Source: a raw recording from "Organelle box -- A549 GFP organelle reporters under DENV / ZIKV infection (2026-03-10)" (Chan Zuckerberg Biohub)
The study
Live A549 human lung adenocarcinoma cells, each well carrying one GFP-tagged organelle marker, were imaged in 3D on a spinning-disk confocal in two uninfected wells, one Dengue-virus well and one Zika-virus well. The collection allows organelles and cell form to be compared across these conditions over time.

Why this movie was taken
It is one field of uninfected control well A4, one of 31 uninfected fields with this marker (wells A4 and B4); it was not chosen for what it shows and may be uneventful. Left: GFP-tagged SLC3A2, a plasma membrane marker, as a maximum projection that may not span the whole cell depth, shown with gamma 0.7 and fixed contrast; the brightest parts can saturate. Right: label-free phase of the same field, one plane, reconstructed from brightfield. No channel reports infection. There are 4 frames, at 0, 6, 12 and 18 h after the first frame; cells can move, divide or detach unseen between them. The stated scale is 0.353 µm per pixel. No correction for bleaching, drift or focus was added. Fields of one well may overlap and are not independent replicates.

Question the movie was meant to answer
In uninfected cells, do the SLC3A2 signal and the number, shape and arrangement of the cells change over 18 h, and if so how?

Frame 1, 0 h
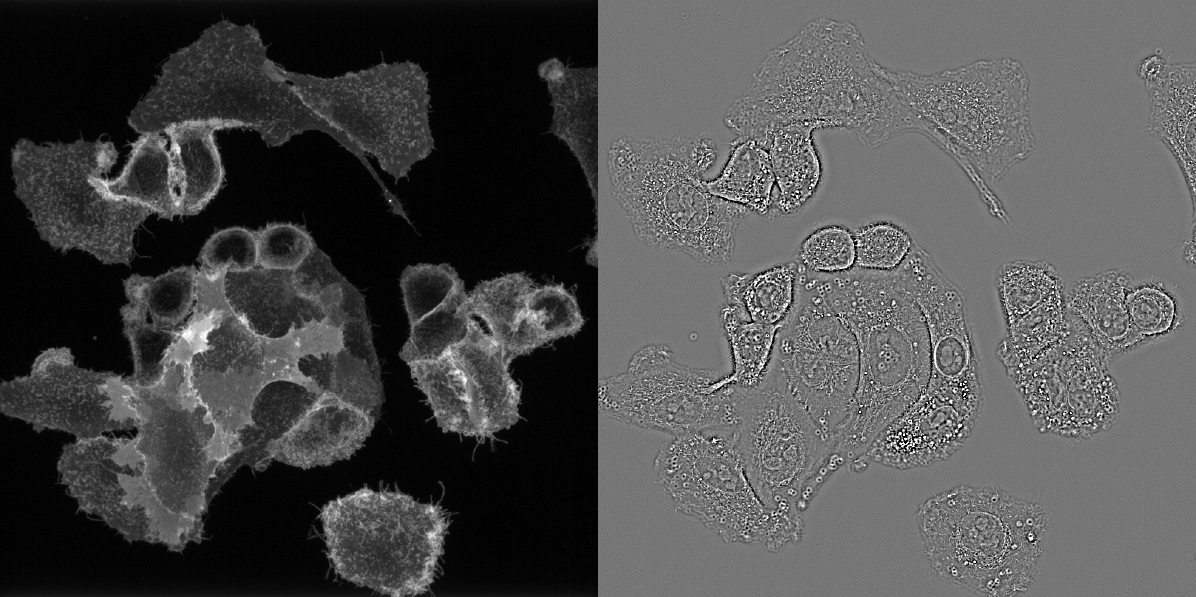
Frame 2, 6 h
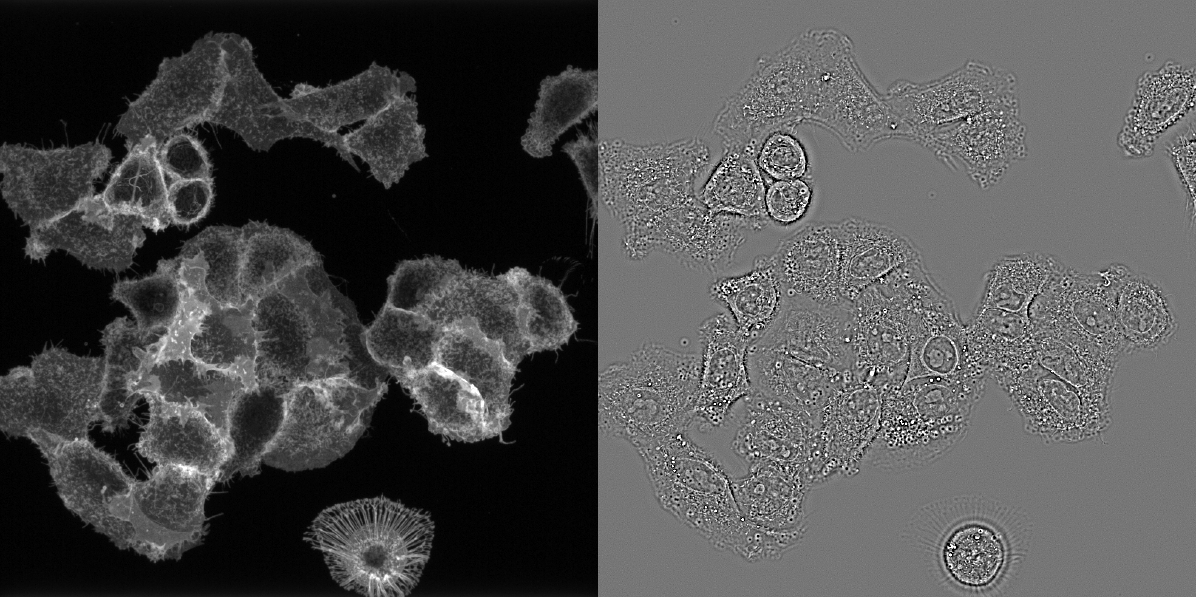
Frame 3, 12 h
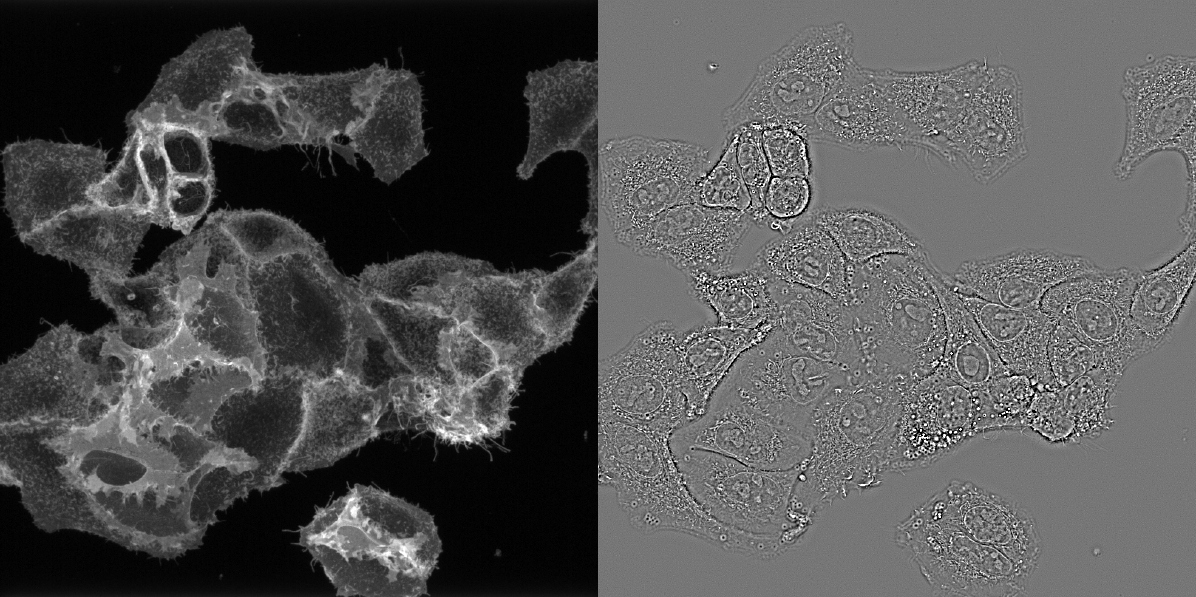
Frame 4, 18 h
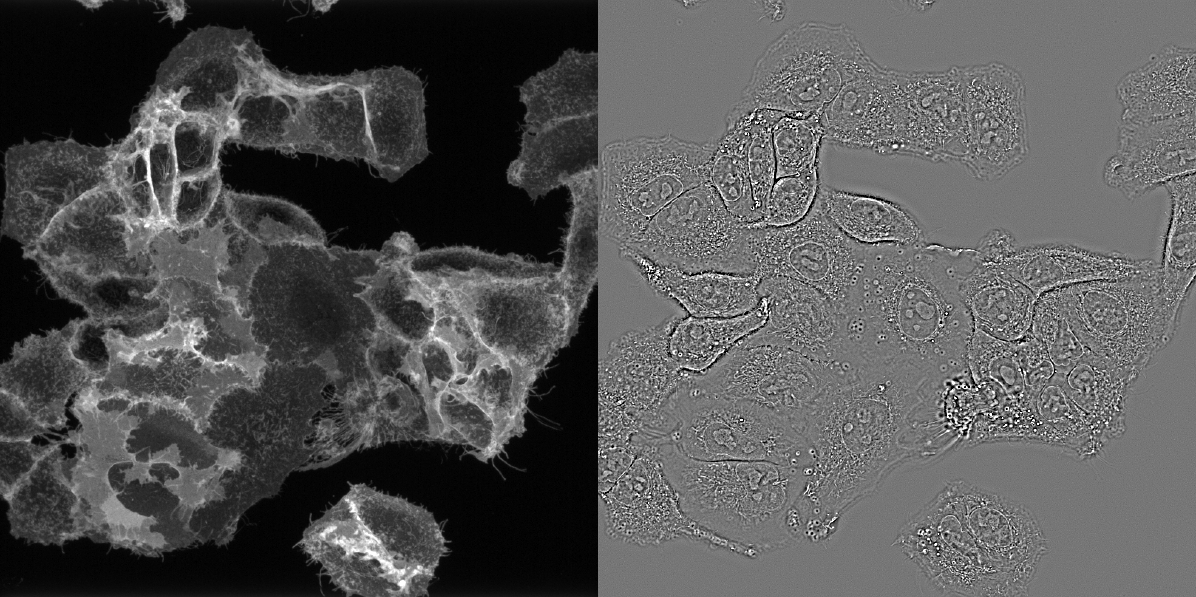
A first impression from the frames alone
SLC3A2 brightness is stepped across stacked lamellae, with extensive overlap between neighbours. Frames: sharply bounded, jagged, evenly bright sheets lie between dimmer cell bodies in every frame and change outline each time. My earlier measurement at 18 h gave near-equal steps from window to sheet to brightest sheet. Inference: each step is an added cell's membranes, so these cells crawl over or under one another instead of stopping at contact. Established knowledge: weak contact inhibition of locomotion is common in carcinoma lines. It matters because overlap area could pass for marker enrichment when infected wells are compared.

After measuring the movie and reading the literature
Bright patches are probably overlapping edges of neighbours
In clusters of uninfected lung-cancer cells, smooth bright patches of a membrane marker lie away from free edges and are probably thin cell edges overlapping neighbours, but this was not proved in depth and their brightness does not reliably count the cells in the stack.

The decisive tests, depth stacks and two membrane colours, could not be run, and the test the finding proposed for itself, brightness at whole-number multiples, did not support it.

What is seen: smooth, sharply bounded, jagged patches of SLC3A2-GFP, brighter than the cell bodies around them, in all four frames. A fixed detector found 81 in the main movie (15, 11, 27, 28 per frame, so sheets may recur); none of the 81 centres lies within 4 µm of a free edge, where 17-28% of cell area lies. Outlines change greatly in 6 h. After undoing gamma, chosen 18 h patches read 28-29 beside windows of about 8, one reads 47, all below saturation.

What is inferred: thin lamellae slide under or over neighbours, placing more membranes within one optical section. At 0 h, 4 of 9 large patches meet a clear border in phase and continue into a neighbour's outline; for the other 5 no border could be assigned (by eye). One lone cell had no patch at 0 or 6 h; at 12 and 18 h two abutting cells, probably its daughters, had one each. I put overlap for most sheets at 75%.

What fails: counting cells by equal steps. Levels spread across the range, 4 of 4 island frames show no periodicity, and pooled signals are weak with different periods. Free single-cell edges read about 10 and do not fit. A ladder blurred by 15-20% cell variation would be missed. The two-cell interface reads three times one-cell level, leaving room for marker enrichment at contacts. The maximum projection hides depth and could itself distort these ratios; it cannot easily create the patches.

Weak contact inhibition is untested. Six-hour frames show no collisions, overlap occurs in cohesive MDCK cells, where changing overlap was measured with two colours (PMC8784505), and a review says malignant cells usually keep homotypic contact inhibition (PMC2927909).

Patches occur in all five other fields opened, including one Dengue and one Zika field (178 detections, 3 near a free edge), at lower cover; some reflect very bright single cells. Bright-patch area differs several-fold between these six fields, so if it is overlap it could pass for marker change. The record has no paper and is silent on this. This is an A549 example of a known behaviour.

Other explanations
1) SLC3A2 enrichment at contact faces instead of overlap: about 18% as main cause; overlap plus enrichment is not excluded. For: two-cell interface about 3 times one-cell level (n = 1). Against: broad jagged sheets reach deep inside a neighbour's outline.
2) One cell's own thin regions alone: about 5%. Against: free single-cell lamellae are only about 10, sheets 22-29. It may make the dark windows.
3) Different marker level between cells: real (near-saturated pair in uninfected1_14); blurs any ladder but does not explain jagged sheets inside an outline.
4) Gamma, saturation or projection alone: about 2%. Sheets survive linearisation and are unsaturated. The projection could not create jagged flat areas from nothing, but it hides depth and can make the dark windows and distort level ratios, so it could produce apparently equal steps.
5) Weak contact inhibition of locomotion: untested. Cryptic lamellipodia occur in cohesive MDCK cells; a review says malignant cells usually keep homotypic contact inhibition, which goes against the first reader's statement.

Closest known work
Nearest: PMC8784505 (passages opened). MDCK cells, mixed LifeAct-mCherry/EGFP: cryptic lamellipodia beneath neighbours, overlap area and its growth and shrinkage over 10 h. Same: changing lamellar overlap in epithelial cells. Differs: two-colour proof, MDCK, collective migration. Left as new: only an A549 island example with an SLC3A2 marker, without depth proof.
PMC12058511 (passages opened): lymphatic endothelial cells continuously remodel overlaps; different cell type, in vivo.
PMC2927909 (passages opened): review; malignant cells usually do not lose homotypic contact inhibition.
PMC10173786 and PMC7810754 (search openings only): lamellipodia-like protrusions at epithelial contacts and extrusion sites.
No paper on SLC3A2 level steps or A549 lamellar overlap was found; openly licensed papers only.

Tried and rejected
Ladder tests per frame and pooled, with simulated power: no convincing ladder; three small pooled p values with discordant periods are reported above. Edge-step scatter: no single increment. Anchoring to free lamella level: no integer fit. My 1:3:5 membrane reading of 8/28/47 was dropped because free lamellae (about 10) are too dim. Rim-contaminated IoU replaced by sheet-only IoU. A check's script failed on a missing module and was redone as a check.

